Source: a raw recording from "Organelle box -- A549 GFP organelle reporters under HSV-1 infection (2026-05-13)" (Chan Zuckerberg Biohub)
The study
The archive filmed live A549 human lung adenocarcinoma cells, each well carrying one GFP-tagged organelle marker, either uninfected or given mCherry-tagged herpes simplex virus 1 (HSV-1) at MOI 3, on a spinning-disk confocal.

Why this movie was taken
It is one of 15 fields of infected well B4 with the VPS35 marker; 9 uninfected fields (well A4) are the control. The collection lets an organelle, cell shape, nuclei and viral signal be followed together. Nobody chose this field for what it shows. Four panels of one field: top left, GFP-VPS35 (retromer / endosomes), a maximum projection that may not span the cells' whole depth; top right, label-free phase reconstructed from brightfield, one plane; bottom left, the virus's mCherry, which fills infected cells, one plane; bottom right, Hoechst (DNA), one plane. Eight frames, at 0, 3, 6, 9, 12, 15, 18 and 21 h after virus was added; cells can move, divide or detach unseen between them. 0.352 µm per pixel. Fluorescence is shown at fixed contrast with gamma 0.7; the brightest parts can saturate. Bleaching, drift and focus are not corrected. No clock or scale bar is printed in the two frames seen.

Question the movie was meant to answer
Do the VPS35 signal, cell shape, nuclei and viral mCherry change over 21 h after virus is added, and if so when and in which cells?

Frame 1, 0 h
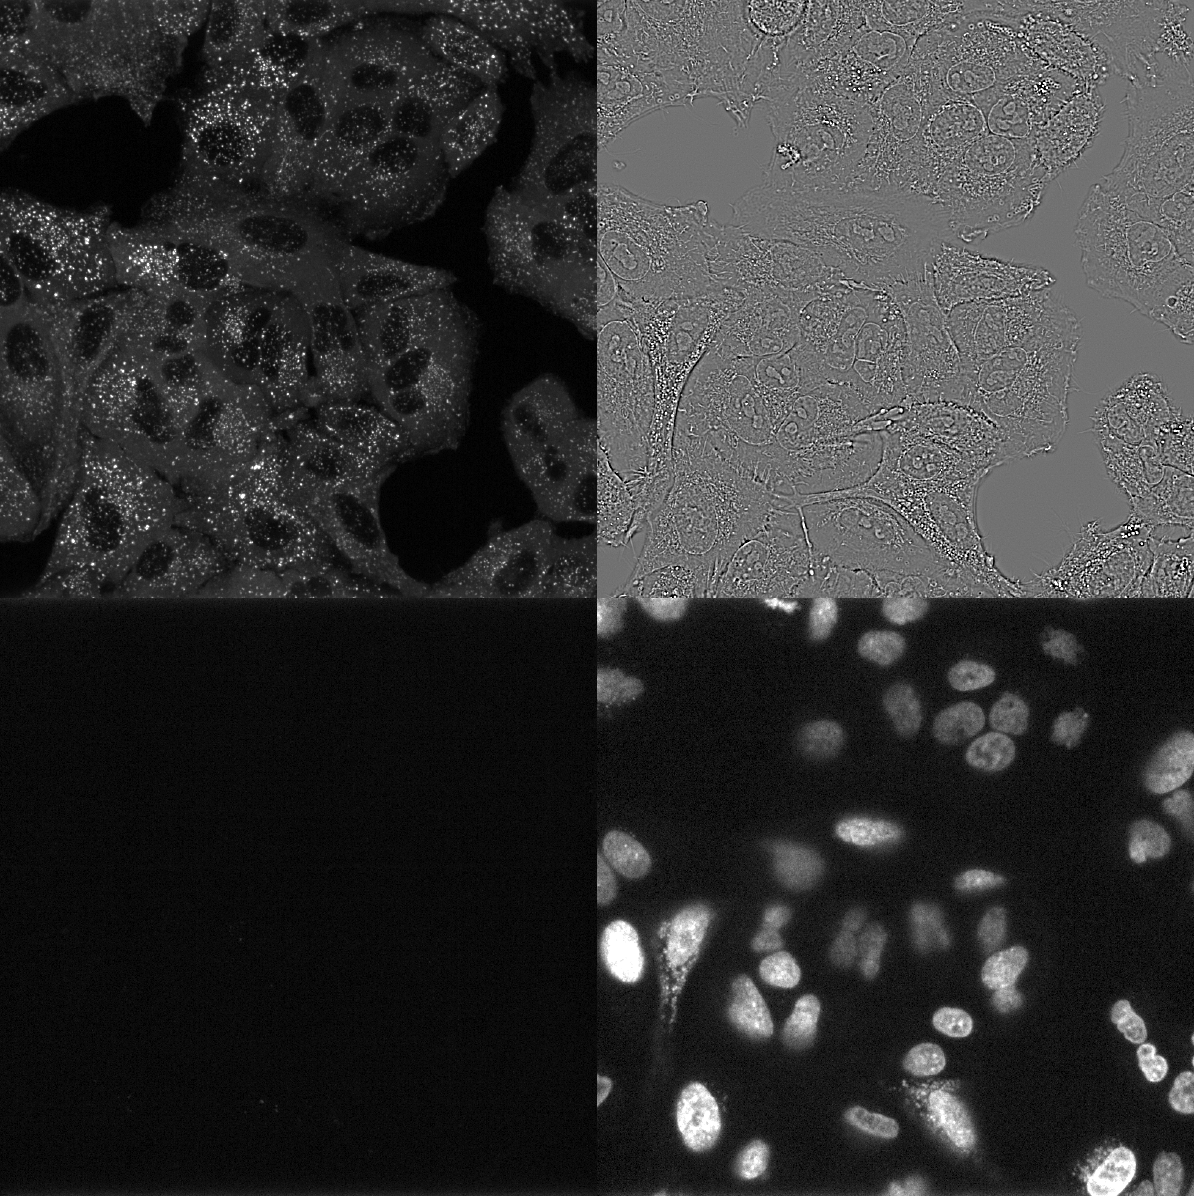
These A549 cells form flat epithelial islands with cell-free gaps between them, and their endosomes carry GFP-VPS35. VPS35 is the core of retromer, which assembles on endosomes and rescues selected membrane proteins from lysosomal degradation, returning them to the trans-Golgi network or cell surface. HSV-1 enters by fusing at the surface or from an endocytic vesicle. Its capsid then travels to the nucleus, where the viral genome is transcribed and replicated. The experiment asks whether endosomes, nuclei and cell shape change as that programme takes over, with mCherry marking cells that express viral genes.

At 0 h the cells look like a pre-expression baseline. mCherry is essentially absent, as expected before a genome has had time to make protein, though this cannot show which cells have bound virus. VPS35 sits on many separate puncta above a diffuse cytosolic pool and is largely excluded from nuclei. Puncta cluster beside some nuclei and are sparse in other cells, so variation precedes infection. Most cells are spread, with interphase nuclei; a rounded cell at the upper edge with bright, irregular DNA is probably mitotic. Several nuclei are already lobed, and a few cells have Hoechst-positive cytoplasmic specks, perhaps dye in lysosomes, so neither feature alone can later be credited to virus.

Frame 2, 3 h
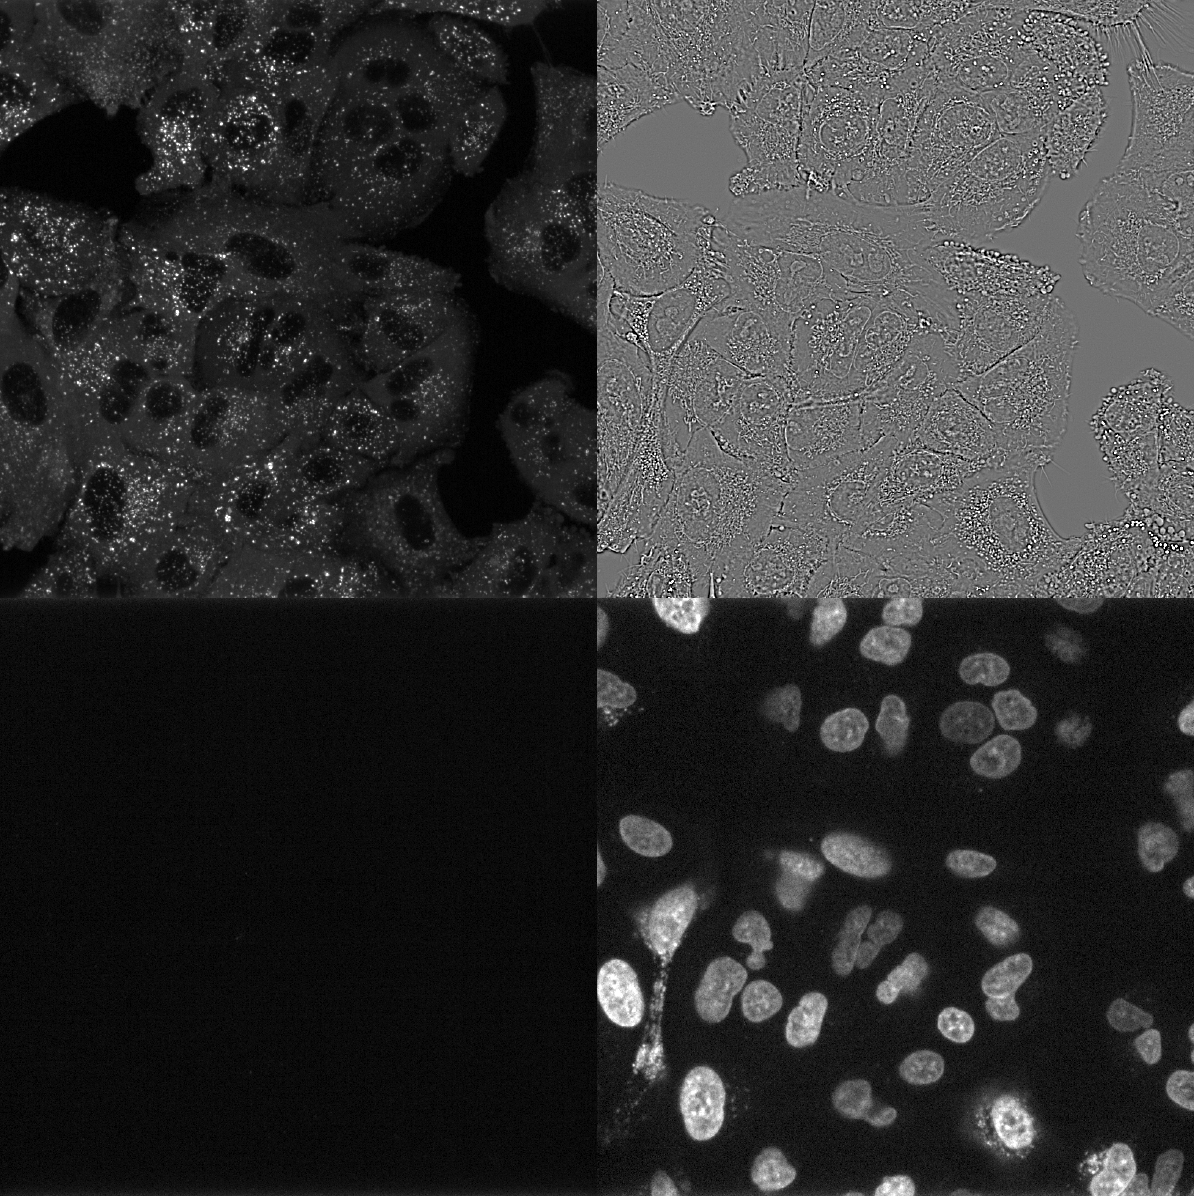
The cells still behave like a motile, uninfected-looking epithelium, and no cell has made detectable mCherry. In other cell types HSV-1 is usually expressing its first genes by 3 h, so infection may be under way below the reporter's threshold, since mCherry must be made, mature and accumulate.

Retromer shows no common response: VPS35 remains punctate over a cytosolic pool and excluded from nuclei, with the same cell-to-cell variation. Cells are instead crawling and reshaping. One with Hoechst-positive specks has gone from elongated to broadly spread beside the lower gap, its specks now ringing the nucleus. A puncta-rich cell pushes into the upper-left gap. In the tapered cell at left, specks gather far down its process, probably lysosomes carried along microtubules, though focus contributes.

The rounded cell at the upper edge is gone, so division is plausible but was not seen. Nuclei look crisper, probably from focus rather than chromatin remodelling, and lobed nuclei persist.

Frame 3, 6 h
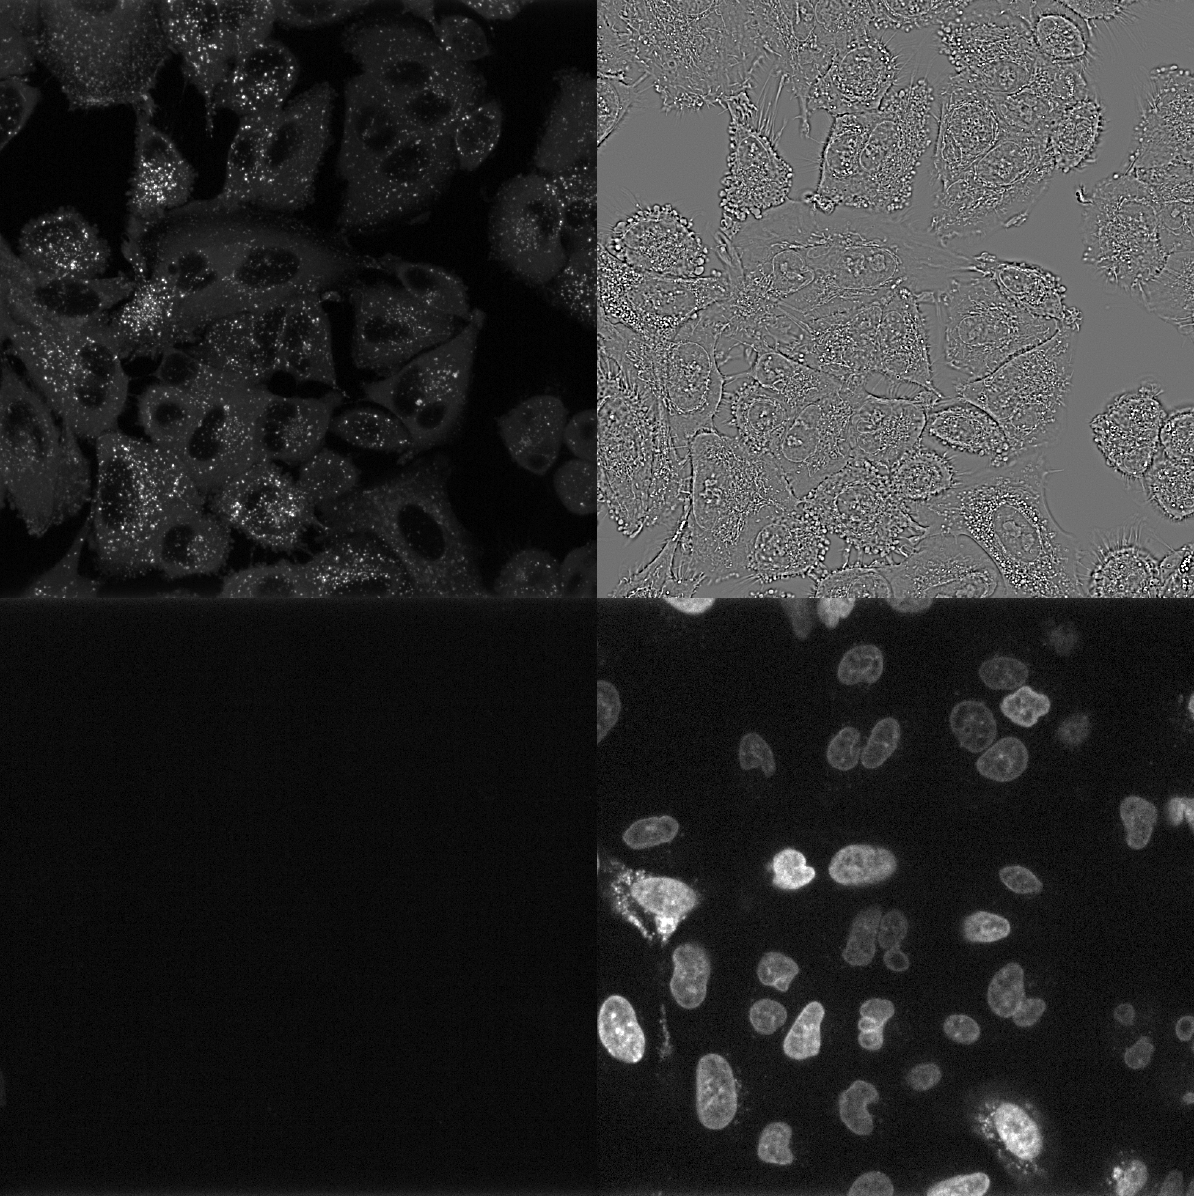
Many cells are now contracting and letting go of their neighbours, the first widespread change. The upper island has split along new cell-free clefts, and cells there and at lower right have narrowed or rounded, so cells cover about 70% of the field instead of 85%. Several have beaded margins, with thin retraction fibres still tethering them where the sheet used to be. The puncta-rich cell that was advancing into the upper-left gap is now a narrow column. The tapered cell has largely withdrawn its process, its specks now beside the nucleus, apart from a short trail.

Rounding and broken contacts are the classic cytopathic effect of HSV-1 (PMC10317221). mCherry is still essentially absent, with one faint cell at the left edge, so contraction leads the reporter. Imaging alone is an unlikely cause: uninfected fields filmed the same way keep spreading over these 6 h. Virus is the likely cause, though the two conditions are different wells.

VPS35 remains punctate. Its crowding in compact cells probably reflects thicker cytoplasm. Overall its signal within cells has fallen by about 28% since 0 h, against 10 to 14% in uninfected fields, so bleaching explains only part. Several nuclei look paler with thin Hoechst rims, possibly early chromatin margination, but focus could do this.

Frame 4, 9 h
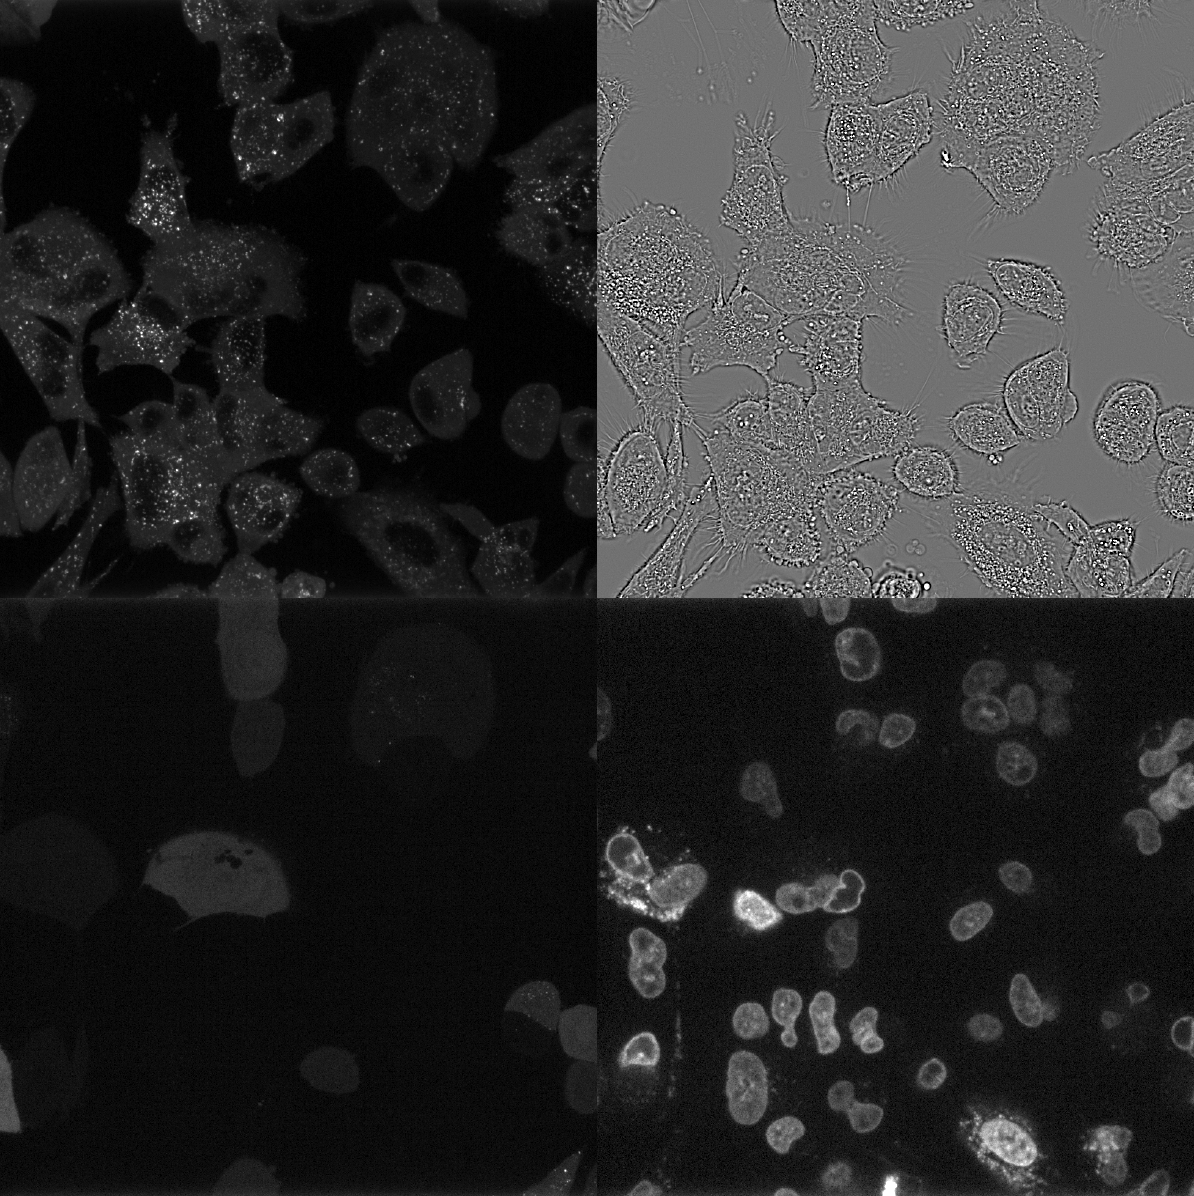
HSV-1 gene expression is now detectable: mCherry fills roughly a dozen cells, strongest in a broad central cell and one at the left edge. The spread in brightness probably reflects different start times or numbers of expressing genomes.

In several positive cells, including the central one and small rounded ones at right, Hoechst marks a nuclear rim around a dim interior. This fits viral replication compartments pushing host chromatin outward, and makes the paler nuclei at 6 h more credible as an early stage.

At upper right, about five nuclei share one smooth outline and faint mCherry. Two small flanking cells, sharply outlined there at 6 h, are no longer separate, so fusion through viral glycoproteins is likely, though unseen. Fine mCherry specks already lie mostly over its nuclei, and similar specks mark a rounded cell at right and its contact with a dimmer partner. The cell just below the syncytium is barely above background.

Contraction has broken the right-hand island into isolated cells, and cells now cover about half the field, while uninfected fields keep filling in. Some contracted cells still lack mCherry, so rounding probably precedes detectable expression. A blebbing cell with condensed DNA at the lower edge is probably dying.

VPS35 remains punctate in the central positive cell but sparse in several rounded ones, some sparse earlier. Its signal within cells is down by about 36% since 0 h, twice or more the uninfected loss.

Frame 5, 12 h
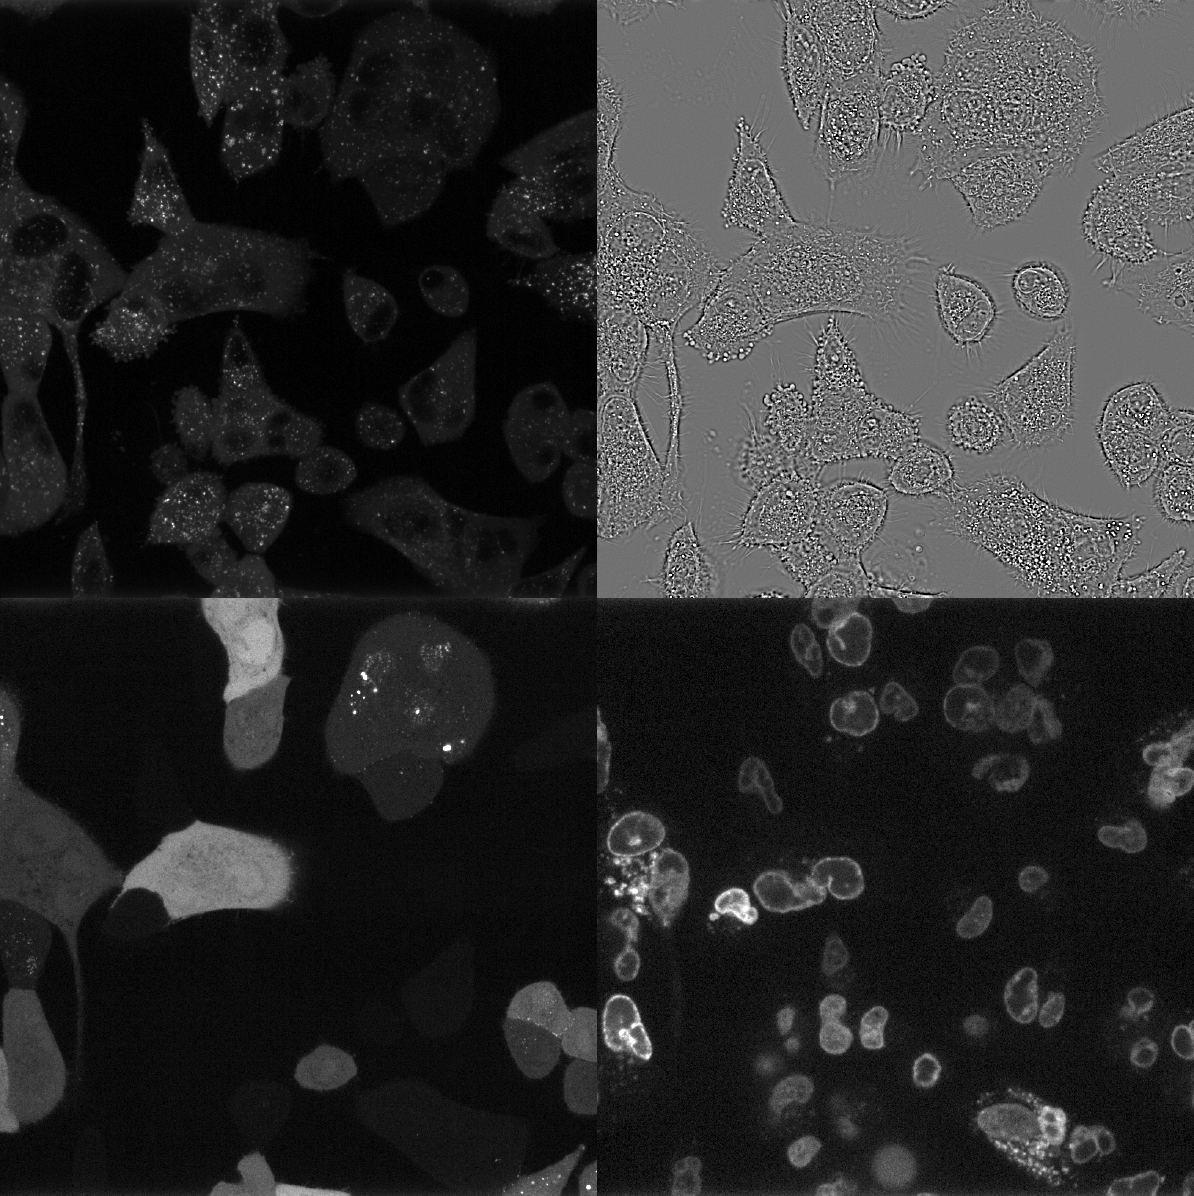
HSV-1 expression is rising steeply. mCherry is much brighter in the central and top cells, whose nuclei now outshine their cytoplasm, suggesting nuclear accumulation. It is newly detectable in others and clear in the neighbour below the likely syncytium. Their seam persists, so that neighbour may have its own infection or be exchanging cytoplasm.

Within the syncytium, mCherry specks have multiplied; fine ones overlie at least three nuclei, with larger clumps outside them. The specks could mark nuclear viral assembly if the reporter is tied to a virion protein; the clumps may be aggregates or degradative compartments. A cell at the left edge has similar nuclear specks. Specks also line a contact between rounded cells at right, possibly virus gathering there.

Hoechst-rimmed, dim-centred nuclei are now more common, strengthening the case for chromatin margination.

The lower central island has broken into contracting, blebbing cells, many with little mCherry, so detachment still does not track the reporter. The dying cell at the lower edge is now a smooth, blurred Hoechst disc, either a ghost of a lysed cell or a dead cell lifted above the focal plane.

VPS35 puncta appear sparser in the central cell but remain abundant in the bright top cells, so high expression does not necessarily disperse retromer, although the signal across the field has fallen about twice as far as in uninfected cells.

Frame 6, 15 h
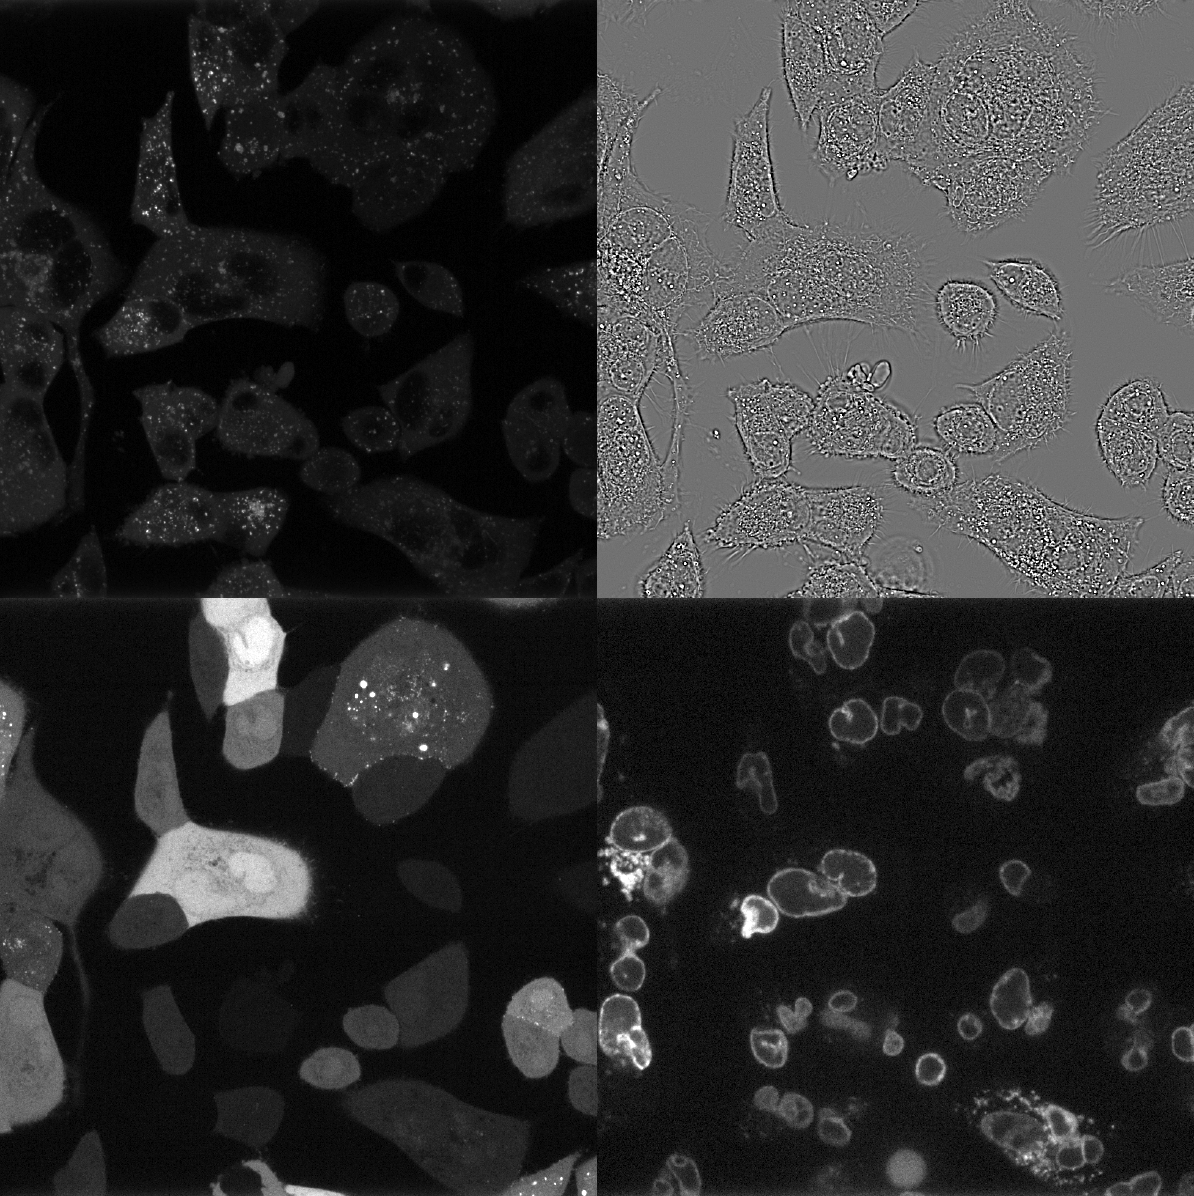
HSV-1 expression has spread to most cells, with mCherry above background over nearly 90% of the cell-covered area, up from about 60% at 12 h. The tapered cell above the central one was barely detectable at 12 h and now clearly makes mCherry, as do several lower cells. Sharp brightness steps at contacts argue against free cytoplasmic mixing, but cannot distinguish late onset from secondary infection.

In the syncytium, mCherry specks no longer trace individual nuclei as neatly; they scatter over and among the clustered nuclei and newly stud the margin, especially near the seam with the neighbour below. Capsids or viral proteins reaching the surface would look like this, if the reporter marks virions, but no particle's path is seen. Nuclei of the central and top cells still outshine their cytoplasm. More nuclei show chromatin rims, which uninfected fields almost entirely lack.

Some contraction was reversible: the blebbing cell beside the top column has spread to bridge it to the syncytium, the small cell attached to the central one has smoothed, and a puncta-rich lower pair, rounded at 12 h, has respread with little mCherry.

VPS35 puncta now look sparser in the brightest top cells, remaining dense in their dimmer left neighbour. In the syncytium some VPS35 has gathered into a patch among the nuclei. Overall VPS35 signal is half its starting level, more than the fifth or so lost in uninfected fields, so bleaching is not the whole cause.

